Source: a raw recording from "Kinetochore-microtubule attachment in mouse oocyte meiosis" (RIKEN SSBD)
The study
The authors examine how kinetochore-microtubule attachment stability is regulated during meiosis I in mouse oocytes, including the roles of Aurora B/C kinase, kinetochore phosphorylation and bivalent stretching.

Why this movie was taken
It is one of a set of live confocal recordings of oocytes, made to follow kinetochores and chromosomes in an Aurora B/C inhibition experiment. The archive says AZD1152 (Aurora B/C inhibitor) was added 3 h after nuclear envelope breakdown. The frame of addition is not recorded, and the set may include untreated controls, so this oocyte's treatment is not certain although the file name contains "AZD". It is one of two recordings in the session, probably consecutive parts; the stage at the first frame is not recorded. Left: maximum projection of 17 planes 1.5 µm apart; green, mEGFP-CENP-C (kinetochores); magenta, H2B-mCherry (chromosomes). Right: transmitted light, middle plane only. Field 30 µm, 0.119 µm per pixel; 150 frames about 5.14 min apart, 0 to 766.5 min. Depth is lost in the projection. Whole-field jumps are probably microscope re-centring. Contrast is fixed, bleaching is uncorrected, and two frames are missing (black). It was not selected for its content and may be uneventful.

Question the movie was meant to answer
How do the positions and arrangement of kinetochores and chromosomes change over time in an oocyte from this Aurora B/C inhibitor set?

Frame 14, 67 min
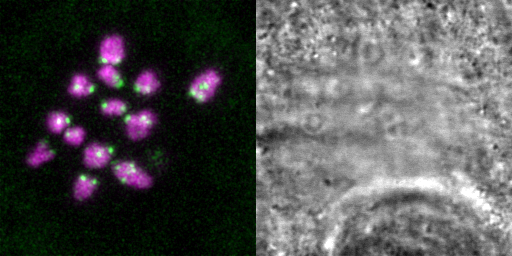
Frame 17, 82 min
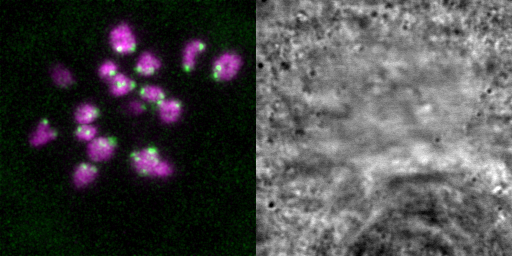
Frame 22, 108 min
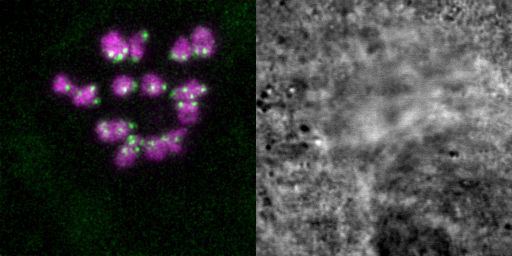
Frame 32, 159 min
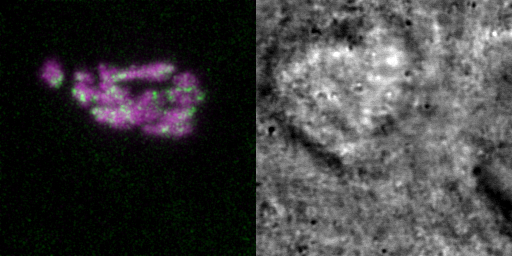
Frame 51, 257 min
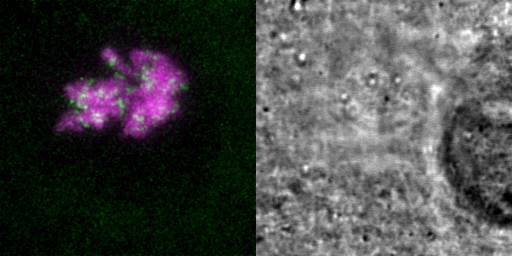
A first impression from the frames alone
A short-lived compartment encloses one end of the chromatin, then disappears as the waisted bar collapses into one mass. Seen: a rounded compartment with a dark rim overlies much of the chromatin at 159 min. It is gone at 175 min, when the chromatin bar has a waist, and by 195 min there is a single rounded mass. Inference: a polar body bulge was probably started and retracted, returning both chromatin sets to one cell. The chromatin waist may mark where a furrow or spindle midzone acted. Known: Aurora B/C supports midzone function and cytokinesis. The middle-plane transmitted image could instead have shifted away from a persisting bulge.

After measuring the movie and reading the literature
A polar body starts, then sinks back
In both of the two mouse egg recordings that covered the first division, a bulge formed around one half of the separating chromosomes, disappeared within about 15-25 minutes, and the two halves then came together again, as earlier papers describe when Aurora B and C enzymes are blocked.

When a mouse egg completes meiosis I, half of its chromosomes leave in a small polar body. Did this oocyte begin that step and take it back? No membrane, spindle or untreated recording was available, so the membrane identity of the rim, a furrow, and the drug as cause could not be tested.

The structure is real. A rounded area with a dark rim appears at 149-154 min, remains to 170 min and is gone at 175 min. A disk-and-ring detector ranks three of its four clear frames first in the movie; the fourth ranks eighth. The chromatin becomes a 19 µm bar with one end inside the area and the other outside. A moderate waist at 170-175 min divides the H2B signal almost equally. The bar then shortens to 11 µm in about 20 min and stays round for about 41 min.

Projection and the single transmitted plane could mislead. The rim could vanish because the plane moved, and a bar turned end-on looks short. In L15 the projected area stays above 90 µm², about twice what an end-on lobe would give, so rotation does not explain the rounding. The mass does become two-lobed again near 257 min, so the sets may lie side by side rather than mix.

Another oocyte, L17, shows the event from the side: a bulge around one chromatin lobe at f45-46 with a deep waist between equal halves, a shallower bulge, a wrinkled edge, then an even arc by f49-50. Here the first shortening, at f47-48, is largely rotation: area and summed signal drop and recover by f50. The chromatin is one mass by f53-54. So the event is seen in 2 of 2 oocytes that reach anaphase; L16 and L8 stop earlier. Both L15 and L17 later resolve many separate chromosomes. Kinetochore counts fit retention of both sets in L17 but not in L15, and are unreliable.

The best account is an aborted polar body: the bulge was resorbed and both sets came back together. That Aurora B/C inhibition caused it is likely, not shown, since treatment is not recorded per oocyte.

The biology is established. Disrupting Aurora B and C with a dominant-negative protein makes mouse oocytes extrude and then retract polar bodies, and the authors liken this to AZD1152 treatment (PMC3937256). A review reports cytokinesis failure with the same inhibitors (PMC4534787). Protrusions also recede when the spindle collapses early (PMC6168559). Only finer timing in two oocytes is left as new. The source paper's full text was not available and its abstract does not mention the event. The finding is correctly observed and sensibly interpreted, but ordinary for this treatment.

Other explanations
(a) Polar body persisted and only the single transmitted plane moved. For: the field re-centres in these frames. Against: the full-stack H2B projection shows both lobes coming together, and L17 shows the outline flattening in side view. About 7% for L15. (b) Pre-existing vacuole or the persistent dark droplet. Against: the droplet is separately visible at f31 and f34, and the compartment appears only as chromatin elongates. About 2%. (c) Cortical bleb unrelated to division. Against: it surrounds one chromatin half in 2 of 2 oocytes at anaphase. About 3%. (d) A dumbbell turned end-on, not merging. In L15 an end-on lobe (~7.5 µm wide) would cover about 44 µm² (my estimate), but area stays 90-99 µm², so not supported, although the two-lobed shape returns at f50-52, so the sets may lie side by side rather than mix. In L17 the test supports rotation for f47-f48: area falls from 103 to 51 µm² and length to 10.3 µm, then both recover at f50 (96 µm², 15.7 µm). The later L17 rounding (f53-54, 96 and 84 µm²) is not explained by end-on viewing. (e) Failure from light damage, overexpression or droplet rather than drug: not excluded.

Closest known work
Nearest opened: PMC3937256. Mouse oocytes expressing dominant-negative AURKC, which disrupts both Aurora B and C, 'initially extruded PBs, but then retracted them' (~95% failure; Fig 6A, Fig 8A, Movie S4). It calls this reminiscent of ZM447439 and AZD1152 treatment and says it gives 100% polyploidy. Same: event, species, stage, pathway. Differs: mutant protein rather than AZD1152, 20-min frames, no kinetochore label. What is left as new is only finer (5-min) timing and a kinetochore label in 2 oocytes. PMC4534787 (opened): review; kinase-dead Aurora-C and high-dose AZD1152/ZM447439 cause cytokinesis failure in MI, and the kinase-dead mutant large polyploid oocytes. PMC6168559 (opened): with flavopiridol, when the spindle collapsed before extrusion was complete, the protrusion 'dramatically receded' (4 of 4). PMC2903667 (Yang 2010) and PMC2995614 (Sharif 2010): original reports, tried but not openable, known here only by citation.

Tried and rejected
Compartment detector on L17: ranks the large droplet in early frames, so no test there. Circle fits to the L17 edge: f42-44 and f51-53 pick interior texture or have no usable edge, and f47-48 contain false edge points, so only f45-46 and f49-50 are used; the smooth outline at f44 is by eye. First waist search picked the bar's end in several frames and was replaced by a search of the central 35-70%; even then frames without a clear waist give ratios near 1 or above. Kinetochore counts, meant to show that both sets were retained: L17 38-39 before and 52-62 at f60-f140, which fits; L15 35-38 in the first nine frames and 22-56 later, which does not show it. Crowding, edge loss and projection make both unreliable. H2B sum in L17 falls from 2403 (f46) to 1634 (f48), then returns to 2372 (f50): projection overlap is the likely reason, but it shows that summed signal is a weak test of retention.

